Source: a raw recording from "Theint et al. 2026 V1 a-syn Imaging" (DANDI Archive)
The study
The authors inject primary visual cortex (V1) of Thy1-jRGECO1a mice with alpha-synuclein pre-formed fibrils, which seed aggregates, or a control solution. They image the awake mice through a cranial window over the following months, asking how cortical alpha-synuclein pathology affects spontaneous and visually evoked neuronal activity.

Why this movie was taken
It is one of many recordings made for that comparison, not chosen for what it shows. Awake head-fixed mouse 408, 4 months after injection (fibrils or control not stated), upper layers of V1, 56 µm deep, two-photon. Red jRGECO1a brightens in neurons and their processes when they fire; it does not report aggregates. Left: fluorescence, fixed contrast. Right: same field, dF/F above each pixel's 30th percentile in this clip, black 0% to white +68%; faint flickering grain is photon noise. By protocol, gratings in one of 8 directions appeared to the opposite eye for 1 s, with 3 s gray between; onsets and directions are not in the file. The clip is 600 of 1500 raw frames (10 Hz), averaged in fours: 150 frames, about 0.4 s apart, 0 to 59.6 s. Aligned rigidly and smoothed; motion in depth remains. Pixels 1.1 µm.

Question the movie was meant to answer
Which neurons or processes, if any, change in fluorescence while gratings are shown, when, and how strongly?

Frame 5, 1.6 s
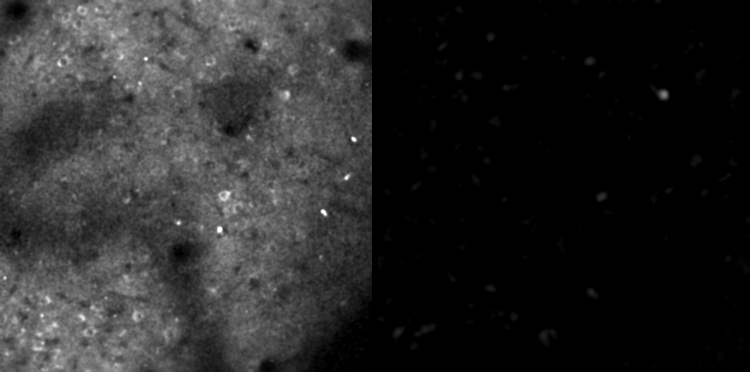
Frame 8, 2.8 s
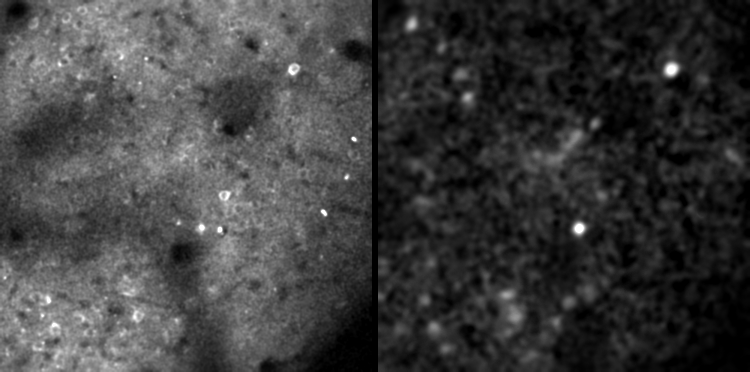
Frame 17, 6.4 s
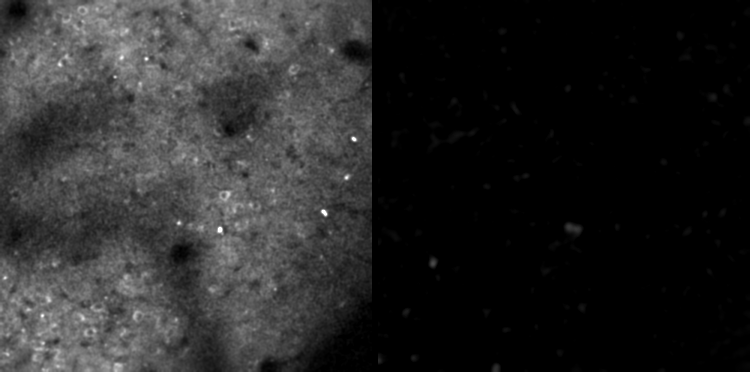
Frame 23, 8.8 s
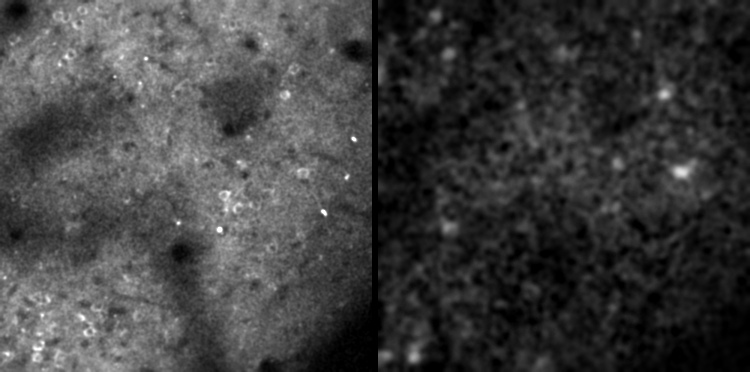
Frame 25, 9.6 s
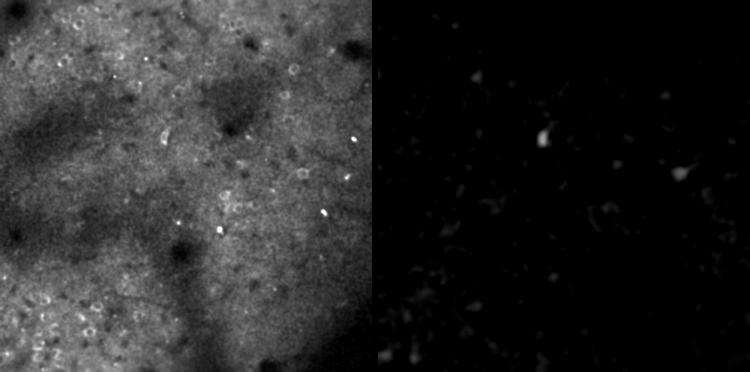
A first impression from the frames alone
Joint events often come as pairs about 1.2 s apart, the first about 0.8 s into the 4 s cycle. The notes treat the joint events as irregular. Taking 0 s, when the cycle-following upper-left soma fires, as phase zero, the events at 0.8, 8.8, 28.8, 32.8 and 44.8 s all fall at phase 0.8 s, and those at 12.4 and 56.4 s at phase 0.4 s. A second neuropil rise follows 1.2 s later in several cycles: 0.8 then 2.0, 8.8 then a partial return at 10.0, 12.4 then 13.6, 28.8 then 30.0, and 32.8 then 34.0 s, with a dip between. No such second rise follows 44.8 or 56.4 s. The spacing is close to the 1 s grating duration, so the pair could be onset and offset volleys that appear only in some cycles, gated by brain state or direction. It could also be a slow rebound of the local network. The event times are from the movie; the onset/offset reading is a guess. The events were picked by eye, and the neuropil as a whole follows the cycle only weakly.

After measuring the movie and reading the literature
Paired whole-field flashes seen, but pairing not established
Brief brightenings of the whole field in this mouse's visual cortex are real, but only 3 of the 7 picked events are followed by another 1.2 s later, which chance can explain, and light that probably leaks from the screen suggests that neither flash marks a grating turning on or off.

The test that would settle this, all 1500 raw frames with logged onsets, could not be run. What follows rests on 15 cycles of one movie.

The mouse's superficial V1 does show moments when neuropil over the whole field brightens by about 10-25% for one or two 0.4 s bins, sometimes with many cell bodies. The rise scales with tissue brightness, static specks hardly change and the image does not shift sideways, so it is neither a laser flicker nor lateral motion. Motion in depth may contribute. Fast falls suit this line, with published half-decay of 110-180 ms.

The pairing is not established. Only 3 of the 7 first events have a detected peak 1.2 s later. Over all blind peaks, 4 pairs sit at that lag where shuffling gives about 4, and autocorrelation is 0.03. Against my reading, large peaks alone do show an excess: 3 pairs among 10 peaks where 0.7 is expected, p 0.03, and 4 among 16, p 0.08; correcting for the lags searched gives 0.16 and 0.25. Planted-pair tests show that three to five genuine pairs would often be missed. None of five other movies shows an excess under either rule. I put chance spacing at about 70%.

The phase preference is weak. The 0.8 s bin exceeds one SD in 7 of 15 cycles, but tests range from p 0.016 to 0.35. A dip after events is suggestive and uncorrected.

The movie probably holds its own stimulus clock. A largely additive step, present even in the tissue-poor corner, peaks at phase 3.2-3.6 s in 15 of 15 cycles and lasts about 0.85 s from phase 3.28 s. A similar step appears in 2 of 4 other grating movies, and not with a black screen. I infer grating light reaching the detector; no log proves it, and in movie 992 part of the step scales with tissue. Many cycle-locked cell spots peak in the next bin. On this clock the first event follows onset by 1.5-2 s, after offset, and the second comes deep in gray. That contradicts the onset/offset reading, whatever the truth about pairing.

What is seen is the events and the step; their causes are untested. A late response is possible: awake V1 reactivates 0.4-2 s after grating flashes. Coherent, state-dependent neuropil fluctuation is also known, and behaviour is unavailable here. Four-frame averaging quantises the lag and could merge or split events, and the excerpt selects which few were seen.

The source paper could not be opened and the record is silent. Treatment is unknown, so nothing here bears on alpha-synuclein.

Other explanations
1. Onset and offset volleys (about 3%). For: spacing near 1 s. Against: inferred grating light precedes the first event in 15 of 15 cycles; pairs in 0 of 5 other movies.
2. Late or delayed OFF response, first event only (about 30% as contributor). For: 7 of 15 cycles above 1 SD, fold maximum p 0.016, latency within the published 0.4-2 s. Against: other phase tests p 0.10-0.35; same-mouse movie 992 lacks the same late bump.
3. Network rebound near 1.2 s (about 15%). For: large-peak excess, uncorrected p 0.03-0.08; soma patterns of first and second event more alike (r 0.16-0.35) than the median at that lag (0.07), though bright frames may share active cells anyway. Against: corrected p 0.16-0.25, autocorrelation 0.03, 0 of 5 other movies.
4. Movement- or arousal-linked activity (about 50% as main driver; unmeasured). For: irregular, field-wide, with dips. Against: nothing measured; lateral shift is unrelated.
5. Motion in depth (about 10% for most of the signal). For: brief, banding across scan rows, static-pattern correlation falls with the field (r -0.66). Against: static puncta steady, different soma sets. Not excluded as contributor.
6. Screen light in the neuropil trace: present, but at phase 3.2-4.0 s, and removed in the corrected trace.

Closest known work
Nearest: PMC4537103 (passages opened). Awake mouse V1 layer 2/3; a grating flash gives an early (0-0.3 s) and a late (0.4-2 s) response, in all recorded cells' membrane potential and in LFP. Same: delayed population activity after a grating. Differs: 17-50 ms flashes 8-10 s apart, electrophysiology and Fura-2. Left as new: only the 1.2 s recurrence, which is not established.
PMC5519560 (passages opened): coherent, brain-state-dependent, stimulus-independent neuropil fluctuations in mouse V1 during gratings, over at least 200 µm. Differs: OGB/GCaMP6s, no pairing.
PMC8643497 (passages opened): fibril-seeded mice have raised correlations in S1 during whisking. Differs: other area, nine months, no pairs; treatment here unknown.
PMC6181368 (passages opened): half-decay 110-180 ms; kinetics check only.
PMC10849505 (abstract only): V1 activity at expected stimulus times; a lead.

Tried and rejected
Raw field trace for phase: replaced, as the 4 s additive step contaminates it. Slow decay as proof of artefact: rejected, half-decay is 110-180 ms. Laser-power change and lateral motion: not supported. Eight-cycle direction repetition: similarity at lag 8 not raised (0.043; other lags 0.019-0.074). Claiming pairing firmly absent: dropped after the power test and threshold sweep. Pooling event phase across movies: not done; the clock is absent in two. Processing: the light step survives in absolute intensity and is not made by dF/F; averaging four frames quantises the lag to 0.4 s and could merge or split events, and the excerpt fixes which few events were seen. Alignment cannot make multiplicative rises; depth motion remains uncorrected.

